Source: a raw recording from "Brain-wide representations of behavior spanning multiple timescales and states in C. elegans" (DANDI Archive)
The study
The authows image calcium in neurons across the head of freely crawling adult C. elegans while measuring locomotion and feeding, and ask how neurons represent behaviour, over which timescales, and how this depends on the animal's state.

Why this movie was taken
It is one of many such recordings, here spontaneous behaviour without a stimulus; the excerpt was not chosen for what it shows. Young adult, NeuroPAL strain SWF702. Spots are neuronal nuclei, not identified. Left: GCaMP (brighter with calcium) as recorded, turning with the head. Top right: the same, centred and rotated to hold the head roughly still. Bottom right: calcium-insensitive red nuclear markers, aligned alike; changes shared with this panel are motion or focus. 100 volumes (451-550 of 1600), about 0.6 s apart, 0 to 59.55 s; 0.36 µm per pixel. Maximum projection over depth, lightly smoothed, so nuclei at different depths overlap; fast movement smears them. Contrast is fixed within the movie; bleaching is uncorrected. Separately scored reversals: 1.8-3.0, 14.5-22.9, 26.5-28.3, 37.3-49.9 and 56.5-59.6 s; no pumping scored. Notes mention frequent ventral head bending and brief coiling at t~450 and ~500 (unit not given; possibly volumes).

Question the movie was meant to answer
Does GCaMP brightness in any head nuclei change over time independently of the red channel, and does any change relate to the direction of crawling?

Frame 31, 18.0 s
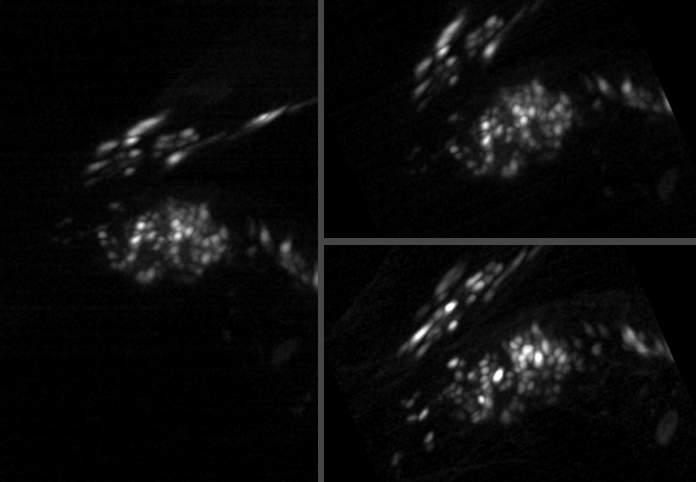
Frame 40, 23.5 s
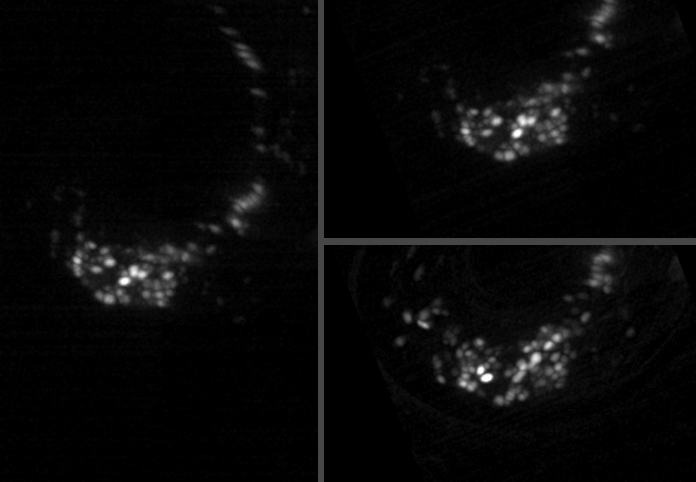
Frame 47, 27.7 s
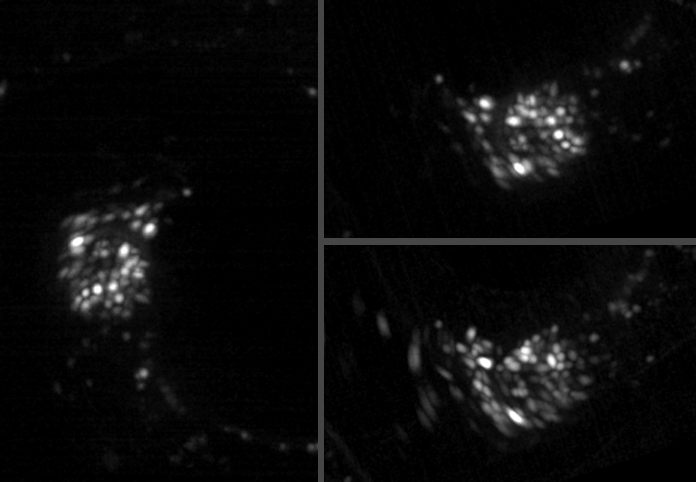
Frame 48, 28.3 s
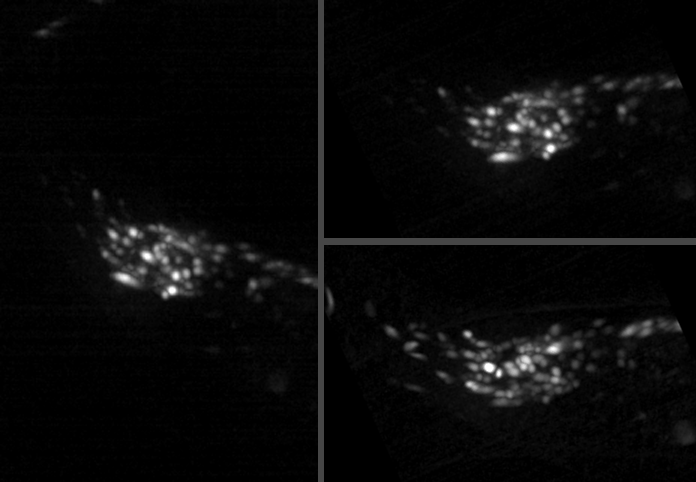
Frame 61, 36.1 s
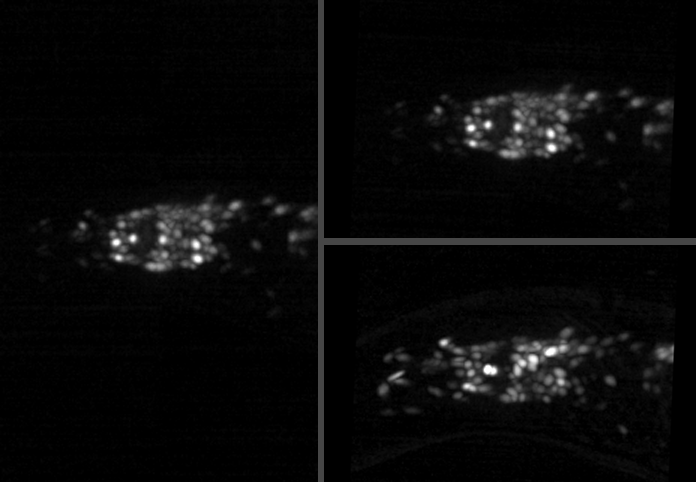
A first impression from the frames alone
A brief scored reversal in a near-coil occurs without the forward/reversal calcium switch. Frames: the pair stays bright at 27.1, 27.7 and 28.3 s and beyond, and the chain keeps fading instead of rising. The pair does dim in both long reversals and begins to dim within about 1.2 s of the 56.5 s onset. So the missing fall is hard to blame only on a 1.8 s duration. Inference: this backing may be a local retraction or uncoiling movement that leaves the forward state running, or a reversal using other cells. It could also mean that scored velocity is misleading in a coil.

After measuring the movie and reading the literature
Brief scored backing without the reversal brain state
In one of this worm's five scored reversals, a 1.8 s one as it left a tight coil, forward-active cells stayed bright and reversal-active cells kept fading; whether the body truly backed could not be tested, and missing command-cell responses in reversals under 2 s are already published.

What could not be tested comes first: whether the worm's body really moved backward at 26.5-28.3 s. The stage follows the head, no midline is available, and the source paper's velocity definition could not be read.

A worm that reverses usually flips a brain-wide switch: forward-active cells dim and reversal-active cells brighten. In one of five scored reversals here this did not happen. I hand-tracked the posterior pair and the chain behind the nerve-ring gap. The pair stayed near its ceiling (P1 538 to 601, P2 620 to 644), while two of three chain cells fell (505 to 364, 634 to 376). At the onsets at 14.5, 37.3 and 56.5 s the pair fell by 60-132 units/s; here it rose by 20. An identity-free box measure agrees on the pair (falls of 35-118 against a rise of 28) and on the chain fall, but not on the small early chain rises at other onsets. The pair was recovering and the chain decaying from the previous reversal, so residual calcium sets part of both slopes. Depth projection and clipping could hide a small dip in the pair, but not a fall of the size seen elsewhere. The excerpt holds only one such event.

Why the label? The 3 s mean velocities are positive, so net backing was small. A similar uncoiling at 9-11 s, unscored, had the same calcium pattern. The movie's fastest head swing falls at 27.7-28.9 s, which suggested a sign error. The check went partly against that: the swing starts only in the label's last 0.6 s, and 7 of 9 swings of 40° or more outside long reversals were not scored. A real, very brief retraction is now at least as likely.

Is the coil special? Nothing shows it. In two other worms, 2 of 2 scorable 1.2 s reversals also failed to raise reversal-active spots, one with a straight head and neck; in that one the forward spot did fall. A 2.4 s reversal gave a partial switch. Against a simple duration rule, the 1.2 s reversal at 1.8-3.0 s went with a hand-measured chain rise.

The nearest published result is Faumont 2011 (PMC3182168): AVA transients accompanied 36 of 40 reversals, and those without were under 2 s. What remains new is only that this single case came at a coil exit.

Seen: calcium traces, head rotation, positive mean velocity. Untested: true backing, cell identity, mechanism. This is a caution about very short velocity-defined reversals, not a new biological finding.

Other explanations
1. Real brief backing without the command-cell calcium signal (about 50%). For: AVA transients were missing in 4 of 40 reversals, all under 2 s; 2 of 2 scorable short reversals elsewhere show no reversal-cell rise; backing would have to fall mainly in the slow-rotation part of the label. Against: net velocity is positive; the 1.2 s reversal at 1.8-3.0 s did show a hand-measured chain rise (not confirmed by box).

2. Velocity sign error from uncoiling (about 35%). Evidence under best explanation; 7 of 9 large swings without a label count against it. Needed test: midline and stage tracks; cannot be run here.

3. Coil-specific circuit that backs the worm with other cells (about 4%). For: A-type motor neurons can drive backing without premotor interneurons (PMC5780044). Against: absence of reversal-cell rise in 2 of 2 other worms, one clearly straight. Needed test: several coiled short reversals; only one exists in what I opened.

4. Residual calcium from the previous reversal sets both slopes and hides a small switch (about 8% as the whole account; certainly contributes).

5. Clipping, smear or mistracking (about 3%).

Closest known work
Nearest: PMC3182168 (opened), Faumont 2011. Freely crawling worms: AVA transients accompanied 36/40 reversals; the few without were under 2 s. Forward bouts without an AVB transient were also under 2 s. Same: brief reversals can lack the command-cell calcium signal. Differs: single identified cells; the passages read do not mention coils. Left as new: only that the one event here came at a coil exit, with several cells seen at once.

PMC8439659 (opened), Hallinen 2021. Velocity is head-point motion projected on head direction. Gives a route to a false sign; does not discuss it.

PMC5030097 (opened), Broekmans 2016. In the escape response the body wave returns to forward during the omega turn. Fits a forward state in the coil; no calcium.

PMC11326294 (opened), Kramer 2024, same laboratory. AVB, RIB and RID switch on as forward movement begins; reversals are periods of backward velocity. No label/state disagreement in the passages read.

PMC5780044 (opened), Gao 2018. Backing without premotor interneurons.

PMC8570696 (opened), Sordillo 2021. Reversals are short and infrequent when AVA is ablated or silenced.

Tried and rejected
- Head swing as sufficient cause of the label: came out against (7 of 9 swings of 40° or more outside long reversals unscored; swing mostly late or after the label). Lowered from my first reading of about 70%.
- Identity-free box measure: confirmed the pair result and the chain fall at 26.5 s, but not the small early chain rises at other onsets or at 1.8-3.0 s.
- Duration alone as the cause: doubtful, since the 1.2 s reversal at 1.8-3.0 s had a hand-measured chain rise.
- Coil as the cause: not supported by 385 and 390.
- Events in 384 (out of field) and 390 at 27.7 s (state not decayed): discarded.
- Direct measurement of backing: impossible, the stage follows the head.
- Automated tracking of all nuclei: not attempted.
- Cell names are not claimed.

